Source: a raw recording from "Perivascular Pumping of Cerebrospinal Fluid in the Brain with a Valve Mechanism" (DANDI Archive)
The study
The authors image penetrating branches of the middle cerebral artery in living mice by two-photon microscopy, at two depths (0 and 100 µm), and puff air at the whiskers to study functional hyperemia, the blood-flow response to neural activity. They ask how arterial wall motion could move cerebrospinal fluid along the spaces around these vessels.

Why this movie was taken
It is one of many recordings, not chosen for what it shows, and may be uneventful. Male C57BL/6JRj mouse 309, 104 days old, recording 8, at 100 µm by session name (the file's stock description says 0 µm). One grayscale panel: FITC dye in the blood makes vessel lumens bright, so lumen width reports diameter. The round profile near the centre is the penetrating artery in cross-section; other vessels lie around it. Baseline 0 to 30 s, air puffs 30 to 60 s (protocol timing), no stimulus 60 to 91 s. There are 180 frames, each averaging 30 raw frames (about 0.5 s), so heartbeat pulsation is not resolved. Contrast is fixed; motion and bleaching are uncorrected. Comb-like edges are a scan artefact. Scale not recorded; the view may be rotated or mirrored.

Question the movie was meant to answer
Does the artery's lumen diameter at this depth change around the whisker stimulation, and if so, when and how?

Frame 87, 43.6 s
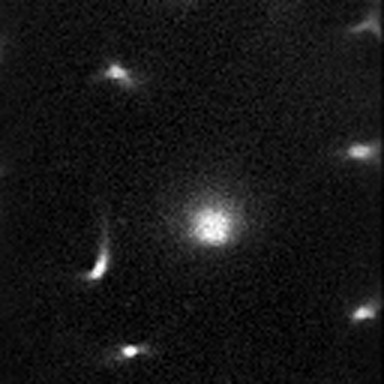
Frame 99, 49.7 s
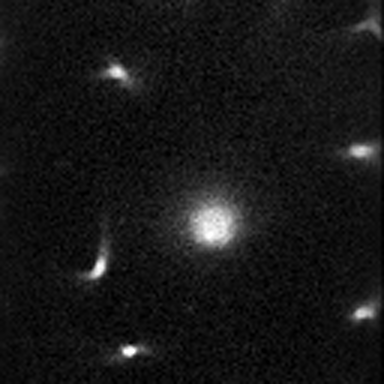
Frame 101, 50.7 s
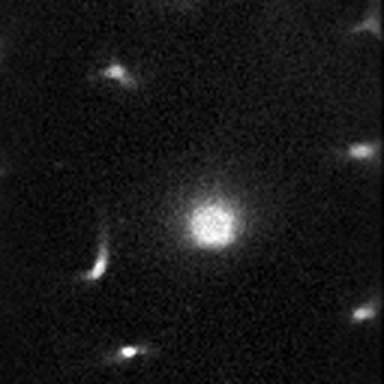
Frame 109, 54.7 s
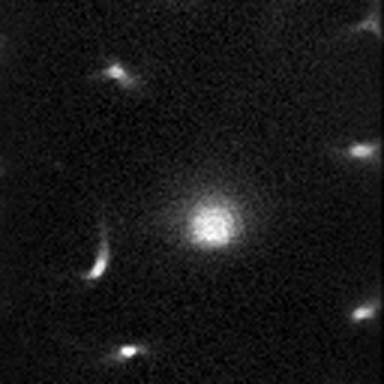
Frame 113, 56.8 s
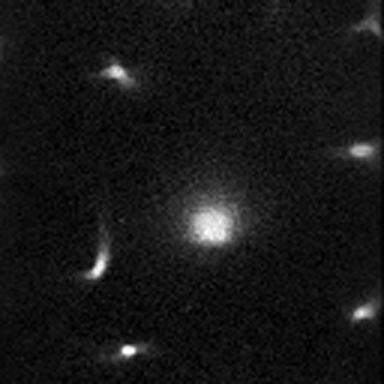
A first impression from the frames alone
A second, full-size dilation about 16 s after the first, under an unchanged stimulus. Frames: the lumen returns fully to rest by about 43.6 s, dips slightly, then widens by about a quarter again by 50.7 s while the puffs should still be running. It is near rest by 57 to 58 s. Earlier notes record another trial of this artery peaking near 35 and 52 to 53 s, so the late peak may repeat as well as the early one. Established: sustained whisker input often gives an early peak plus a plateau or late rise, and arterioles show slow vasomotion. Inference: repeated late timing would suit a stimulus-reset vasomotion cycle or a paced renewal of neural drive better than a random movement. Two full dilation and constriction cycles would also move the perivascular wall twice, where a plateau would move it once.

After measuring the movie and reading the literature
Brain artery widens twice during one whisker stimulus
During a nominally continuous 30-second run of whisker air puffs, a small artery in a mouse's brain widened by about a quarter, returned to its resting size, then widened almost as much again about 15 seconds later; two dilations were seen in 3 of the 6 recordings examined, from 2 of 4 mice.

What could not be shown comes first. Whether the second dilation is locked to the puffs was tested on the only two matching trials and not established, and its cause is untested: no neural, astrocyte, pressure or behaviour signal and no puff log exist in the record.

What is seen is clear. The penetrating artery widens by about 24% at 35-36 s, returns to its resting width by about 44 s, widens again by about 22% at 51 s, and is near rest before the puffs should end. This survives changes of threshold and gamma and is visible by eye. Neighbouring capillaries do not follow it and transient shifts stay below 0.6 px. Half-second averaging of a complete recording cannot create it, though it can hide brief movements. A disturbance near 47 s, at the second onset, proved mostly to be flicker in one edge capillary.

Two dilations within the puffs occur in 3 of 6 movies, from 2 of 4 mice. A second trial of this artery peaks at 35.3 and 52.4 s. An artery in another mouse peaks at 34.5 and 48.0 s, only about 5% each, and again at 63.1 s, after the puffs. The same mouse's upper plane has one peak and a slow decay; two other arteries respond weakly or not at all.

The first rise in the two trials agrees within 0.3 s, but the second begins at 47.1 and 49.9 s, and the agreement of the late traces is matched by 15% of circular shifts. I also withdraw the idea of a constriction below rest: the trough lies within baseline scatter. The jitter argues somewhat against a fixed pause in the puffs. It leaves two readings: a loosely timed slow vascular cycle sustained by input, which I favour at about 0.45, and an unlogged behavioural event at about 0.3. The large event after the puffs in the second mouse counts against a need for ongoing stimulation.

The nearest opened paper reports, in awake mice under 30 s of whisker puffs, an early peak and a later astrocyte-dependent rise (PMC9780254). A model paper describes a smaller secondary dilation 10-15 s after dilation onset following brief activity (PMC13138759). What remains new is the complete closure and near equal renewal within one nominally sustained stimulus. I did not find that in ten searches, and the source paper could not be opened. It matters modestly: in these trials the wall makes two full excursions per stimulus, which models of fluid pumping by wall motion could take into account.

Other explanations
1. A behavioural or arousal event (whisking, fidget) during the puffs, about 0.3. For: such events dilate cortical arteries (established); the second onset jitters; in rec_16006621 tissue shifts of 0.4-0.7 px accompany all three dilations and in rec_16006571 shifts of 0.66 px occur at 52.4-52.9 s, though widening arteries may cause these. Against: no whole-field jump clearly precedes the second rise in the main movie; second events occur in 3 of the 4 movies with an early peak of at least 5%. No behaviour log; the record does not say awake or anaesthetised.
2. Puffs paused, given in trains, or changing whisker contact, about 0.12. For: the record says only 'whisker stimulation from 30-60 s'. Against: second onsets differ by 2.8 s within one artery and up to 4.3 s across mice, and the second event is absent in rec_16006568.
3. Independent vasomotion falling there by chance, about 0.1. For: circular-shift fraction 0.15; a +5% event (prominence 0.088) at 23.7 s in rec_16006571, before puffs, coincident with a brightness step in two capillaries. Against: size in mouse 309.
4. Imaging artefact, below 0.03: checks. In rec_16006571 capillary D does correlate with the artery (area 0.52, brightness 0.43) and two capillaries dim to 0.6-0.8, so focus was less stable there than in the main movie.

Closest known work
Nearest opened: PMC9780254 (Institoris 2022; passages). Awake mice, penetrating arterioles, 30 s whisker air puff: early peak within 5 s, then progressively increasing diameter; smooth-muscle Ca2+ drops at about 2.5 s and 20-30 s; late phase reduced by clamping astrocyte Ca2+. Same: two phases under 30 s of puffs. Differs: the late phase there is a growing one in averaged traces; left as new here is a full return to rest and a nearly equal, separate second dilation that closes before the nominal end of puffs, in single trials. Averaging across jittered trials could hide this, so it may be the same phenomenon.
PMC13138759 (systems model 2026; passages): delayed myogenic response makes about 0.1 Hz oscillation; cites awake data with undershoot at 6-7 s and a smaller secondary dilation 10-15 s after dilation onset for brief activity; proposes that endfeet sensing constriction retrigger dilation. Same: redilation at similar delay. Differs: brief stimulus, smaller second dilation.
PMC11023696 (Plastic vasomotion entrainment; passages): vasomotion entrained to 0.25 Hz visual input. Differs: rhythmic stimulus.
PMC7441569 (passages) and PMC12567072 (passages): fluid consequences of arterial dilation; no double dilation found in the passages read.
PMC9941497 and PMC7758068 seen only as search results: state-dependent slow arterial oscillations.
PMC7758506 opened for keywords, no match.

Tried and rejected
Motion as cause: flagged 46.9-48.4 s, traced mainly to one flickering edge capillary. Undershoot before the second peak: withdrawn, within baseline scatter in the main movie. Resting rhythm at a matching period: none clear. Phase-locking from two trials: inconclusive. The r=0.83 between the two trials over 30-62 s is not used, because the shared first peak inflates it. Depth dependence: not claimed; all doublets are at 100 µm, but rec_16006626 at 100 µm lacks one and only one 0 µm movie responded. Steepest-edge diameter: too noisy alone.

